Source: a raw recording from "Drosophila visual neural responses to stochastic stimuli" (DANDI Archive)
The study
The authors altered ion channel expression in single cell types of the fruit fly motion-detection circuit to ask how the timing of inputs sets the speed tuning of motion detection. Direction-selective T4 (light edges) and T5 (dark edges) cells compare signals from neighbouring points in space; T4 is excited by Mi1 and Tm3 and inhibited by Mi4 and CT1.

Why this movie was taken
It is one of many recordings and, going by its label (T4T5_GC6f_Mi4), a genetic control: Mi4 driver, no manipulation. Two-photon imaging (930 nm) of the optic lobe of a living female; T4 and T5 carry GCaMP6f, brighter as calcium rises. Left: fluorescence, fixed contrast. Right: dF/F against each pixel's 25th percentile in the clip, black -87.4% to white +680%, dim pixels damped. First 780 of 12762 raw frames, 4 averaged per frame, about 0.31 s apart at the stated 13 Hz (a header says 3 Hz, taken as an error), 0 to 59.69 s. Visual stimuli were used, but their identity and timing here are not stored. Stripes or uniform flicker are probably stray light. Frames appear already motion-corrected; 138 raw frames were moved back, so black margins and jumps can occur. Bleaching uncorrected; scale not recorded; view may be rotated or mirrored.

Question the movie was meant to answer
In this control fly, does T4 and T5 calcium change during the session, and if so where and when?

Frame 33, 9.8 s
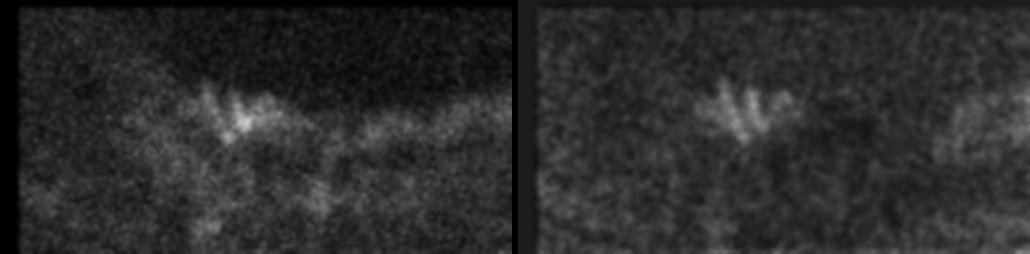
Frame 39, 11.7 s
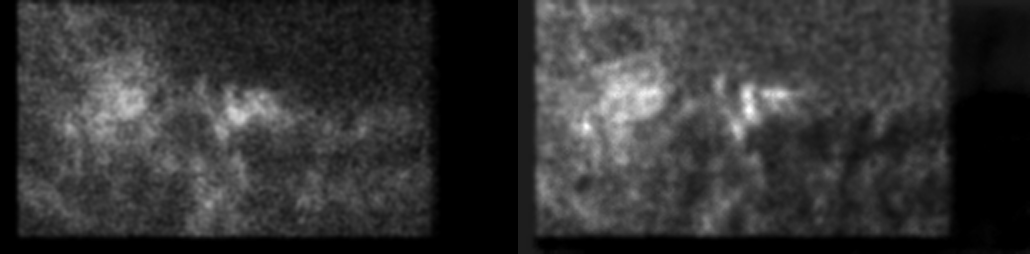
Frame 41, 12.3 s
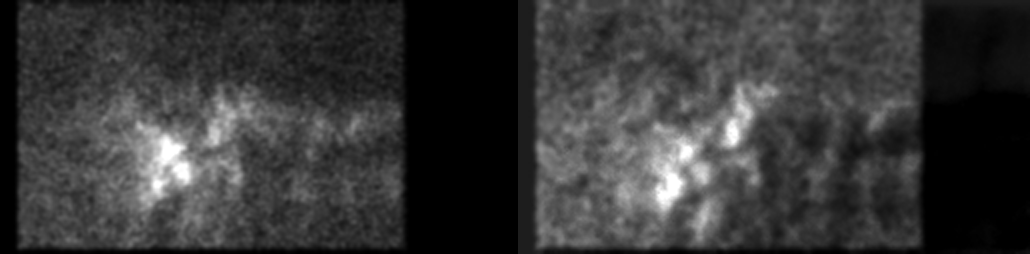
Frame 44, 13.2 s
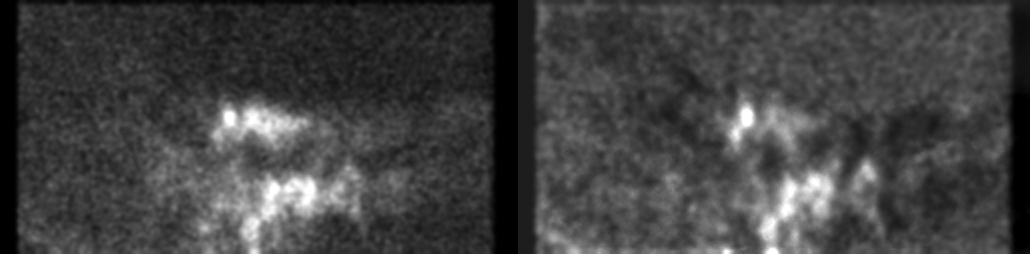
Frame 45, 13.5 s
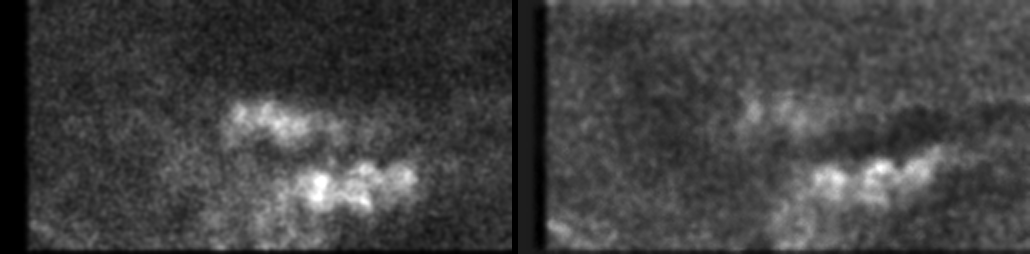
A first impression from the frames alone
Upper-band strands open the light outward sequence out of spatial order, and repeat it about 49 s later. Seen: the inner strands peak at 10.2-10.5 s, before the outer corner of the arm (11.4 s) starts a relay that returns past them, and the same site is bright again at 13.2 s. The strands-then-corner order recurs at 58.8-59.7 s. The strands do not open the dark sequence at 23.7 s. A single edge on one continuous map should not recruit this site first and then start from the far corner. Inference: the strands may view a different patch of visual space (a folded map or a second neuropil), prefer another direction, or respond to light onset at the screen border. The arm and junction brightening at 48.6-49.8 s follows the outer-arm response by roughly the interval that separates strands from corner here, as a second patch reached in mirrored order might. No matching late response is clear after the light inward sequence.

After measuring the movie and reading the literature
Inner upper-band cells fire before the main wave
In one fly, cells at one end of a motion-sensing band brightened about a second before the main wave of activity in 2 of 2 outward light sweeps, although the same cells fired in their proper turn when light swept the other way; what triggered the early response is unknown.

Missing or failed tests first. The cause cannot be tested without the stimulus log, screen geometry and receptive-field maps. A mirrored-edge account failed two of three predictions: no early upper-band response in the dark outward sweep, no late arm or lower-band response after the light inward sweep, and only a weak one after the dark inward sweep.

The observation itself holds in 2 of 2 outward light sweeps in this fly. Strands at the inner end of the upper band rise at 9.5 s and peak at 10.2-10.5 s; the outer corner peaks at 11.4 s, and a relay then runs down the arm and lower band until about 14.3 s. The corner is on the image border and visible from 10.5-10.8 s, so the lead is about one second. Strands peak again at 59.1 s and the corner appears at 59.4 s, but the clip ends before a relay. That the stimulus repeated is supported by matching relay frames in another fly; stray light favours it in only 3 of 6 movies. The dark outward sweep (0 of 1) has no strand opening.

A scrambled map is not needed. The upper band carries the inward waves and the arm and lower band the outward ones, and in the inward light sweep the strands fire in turn, after the outer end. Their early pattern resembles that wave (r 0.75). Against a simple opposite-direction account: the strands respond nearly as strongly in outward as in inward light sweeps (z 71 and 64 vs 104), are weakly active in steady light, and show inward order in only one of two early events. The 13.2 s response at the site matches the early one poorly (r 0.36).

Processing could have shaped details. Four-frame averaging limits timing to 0.31 s, so the one-second lead survives but the finer lags are one to three frames. Moved-back frames reduce confidence at 11.4-13.5 s, including depth. Early strands fall in frames with small shifts, and unregistered and two registered analyses agree. One focal plane cannot exclude focus change or overlapping layers. The 60 s excerpt, about 6% of the recording, gives only two outward light sweeps.

Other flies: 1 of 5 clear, 1 ambiguous, 3 with nothing at threshold, planes unmatched.

The source paper was unavailable. Direction layers and T4 flash responses are known. What remains is a local early event of unknown trigger, most likely a display or border signal.

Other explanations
1. Separate patch of visual space or folded map (reader): about 0.15. For: the same site fires twice in A; a weak late arm response in dark B could be a mirror. Against: strands fire in order in light B; no mirrored late response in light B, no early one in dark A.

2. ON flash or light onset: about 0.2. For: early event only in light sweeps, within about 0.6-0.9 s of stray-light onset; it would explain dark A being empty; T4 flash responses are documented. Against: at light-B onset the strands read -1, -1, 0 (32.9-33.5 s) while the outer end is at z 75; the event is local.

3. Vertical-motion sublayer or another direction component: about 0.15. For: early and 13.2 s events differ by about 5 px in depth, and the ROI responds to A and B. Against: depth difference rests on poor registration; early pattern resembles light B.

4. Spontaneous or state-related activity: about 0.05. For: z 20 in steady light at 40.3-40.9 s, same pattern as early A (r 0.86). Against: 3-4 times weaker; strand, corner and stray light repeat at 48.6-48.9 s.

5. Motion or focus change: about 0.05. Large shifts (frames 38-43) follow the event and are small in C, but focus along the optical axis cannot be measured.

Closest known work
Nearest opened: PMC5047565 (passages), imaging T4/T5 terminals in lobula plate layers during gratings. Same: layer-specific direction maps. Differs: passages read cover gratings and activated regions, not edge relays or a response ahead of one.

PMC5582866 (opened, passages): four T4/T5 subtypes in four direction layers, preferred-direction enhancement and null-direction suppression. Same: opponent layers. Differs: small light or dark spots in the passages read; no early event.

PMC13211874 (opened, passages): C2/C3 block enhances T4 responses to full-field ON flashes and non-preferred motion; control T4 ON step response averages 0.19 dF/F in 9 flies. Same: T4 can respond to ON flashes. Differs: no spatial sequence.

Left as new: only the local early event before the relay, in one fly (2 of 2 outward light sweeps) and clearly in 1 of 5 others, with unknown cause.

PMC8371135 and PMC6797552: search results only, not opened.

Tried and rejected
Reflected or mirrored edge as a full account: 2 of 3 mirror predictions failed, so it was reduced to one possibility.

Inward order in both early events: present in C, absent within the strands in A.

13.2 s return as the same signal: weak (r 0.36 raw, 0.22 high-pass).

Stray light as proof that C repeats A: C fits A better in main, other3 and other4, but B better in other2, other5 and other6 (3 of 6 each). The matching relay frames in other4 (37/39 and 194/195) are the better evidence; lag there is about 48 s.

Light-onset flash as the sole cause: disfavoured by light B, not excluded.

Lateral motion: disfavoured by offsets.

A failed script was rerun.

